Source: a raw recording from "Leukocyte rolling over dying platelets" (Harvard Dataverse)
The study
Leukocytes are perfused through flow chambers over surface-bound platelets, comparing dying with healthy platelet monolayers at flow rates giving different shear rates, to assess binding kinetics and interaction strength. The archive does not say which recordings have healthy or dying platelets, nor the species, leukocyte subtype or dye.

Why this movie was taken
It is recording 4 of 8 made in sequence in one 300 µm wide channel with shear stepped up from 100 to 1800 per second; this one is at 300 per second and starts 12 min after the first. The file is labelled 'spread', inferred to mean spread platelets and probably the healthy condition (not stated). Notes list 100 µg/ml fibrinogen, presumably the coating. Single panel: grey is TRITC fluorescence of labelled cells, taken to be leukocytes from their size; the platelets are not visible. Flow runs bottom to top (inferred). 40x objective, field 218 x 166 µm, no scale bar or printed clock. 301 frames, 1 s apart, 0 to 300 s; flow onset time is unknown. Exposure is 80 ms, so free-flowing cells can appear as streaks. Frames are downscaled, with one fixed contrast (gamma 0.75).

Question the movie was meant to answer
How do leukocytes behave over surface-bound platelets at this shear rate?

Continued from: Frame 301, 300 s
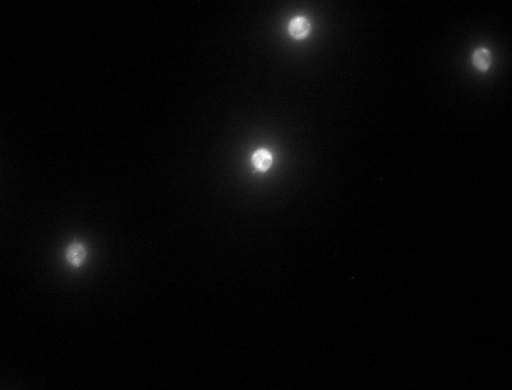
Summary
Leukocytes crossing the platelets are dragged by flow while short-lived bonds restrain them. Bonds break at the rear and form ahead, so a held cell rolls; in other work P-selectin and PSGL-1 do this, but neither is labelled here. Rollers moved at a median 1.6 µm/s, the middle half of all one-second steps lying between 0.9 and 2.9 µm, whereas a free cell at 28 s moved at least 2 mm/s. Slow rolling was broken by abrupt slips, most lasting one or two seconds, of up to 20 µm in one second (14 µm at 129 s, 20 µm at 196 and 202 s), usually followed by braking, and by near-stops. The cell entering at 89 s crossed in about a minute. By 156 s only one creeping cell, clipped by the side edge, was in view; six rolled together at 219 s and four remained at 300 s. Large slips coincided between cells no more often than chance, which points to local bonding, although several cells lurched together at 23 to 24 s. Underneath, cells shared a small rhythm of longer and shorter steps in alternate seconds. No lasting arrest or spreading was seen.

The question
At 300 per second, leukocytes roll slowly and unevenly over the surface without firm arrest. The movie answers this clearly for cells in view: the 0 to 23 s displacements establish rolling, the 89 to 148 s track shows sustained binding, and 196 to 300 s shows independent slipping and braking. The next recording at the same shear gives the same median pace, 1.6 µm/s. The wider question is answered only partly. Most rollers entered already bound, so capture rates are poorly sampled, and cells leaving view have unknown fates. Unlabelled platelets leave fibrinogen binding possible, and the molecules and platelet condition unknown. Neither recording shows how shear or platelet death changes binding.

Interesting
First, slow cells taper upstream and then round up as they advance or quicken (221 to 226 s, 248 to 258 s, 285 to 289 s), and after the first of these a fine process swings to the downstream side by 228 s. This could be a rear tether loading, failing and streaming forward; in other work single tether breaks cause forward jumps and some become slings (PMC4928115), though at higher shear stress. Confidence is moderate, because turning of an uneven cell could mimic the taper. Fast imaging of a membrane dye, with and without P-selectin blockade, would test it.

Second, between 277 and 300 s a spot on the central cell swings from its downstream to its upstream flank over roughly half a turn's travel; an earlier projection on that cell made a similar change between about 239 and 252 to 256 s. Rotation is likely; whether the spot is a bleb, attached particle or tether is uncertain. Platelet and membrane labels with near-surface imaging could identify it.

Third, from 272 to 287 s the cells step farther in the same alternate seconds, the most tightly held one nearly halting in between, and the next recording shows such a rhythm too. A pump ripple is the likely cause (step motors can make low flow unsteady, PMC7231304), its true frequency hidden by one-second sampling; uneven frame spacing is less likely. Confidence is high that it is shared, moderate that it is flow. Faster imaging with tracer beads would settle it.

Fourth, cells sometimes veer sideways during slips, by about 5 µm at 129 s and about 14 µm in total from 198 to 219 s. Patchy ligand or off-centre tethers could steer them. Confidence is low to moderate, since flow looks slightly oblique.

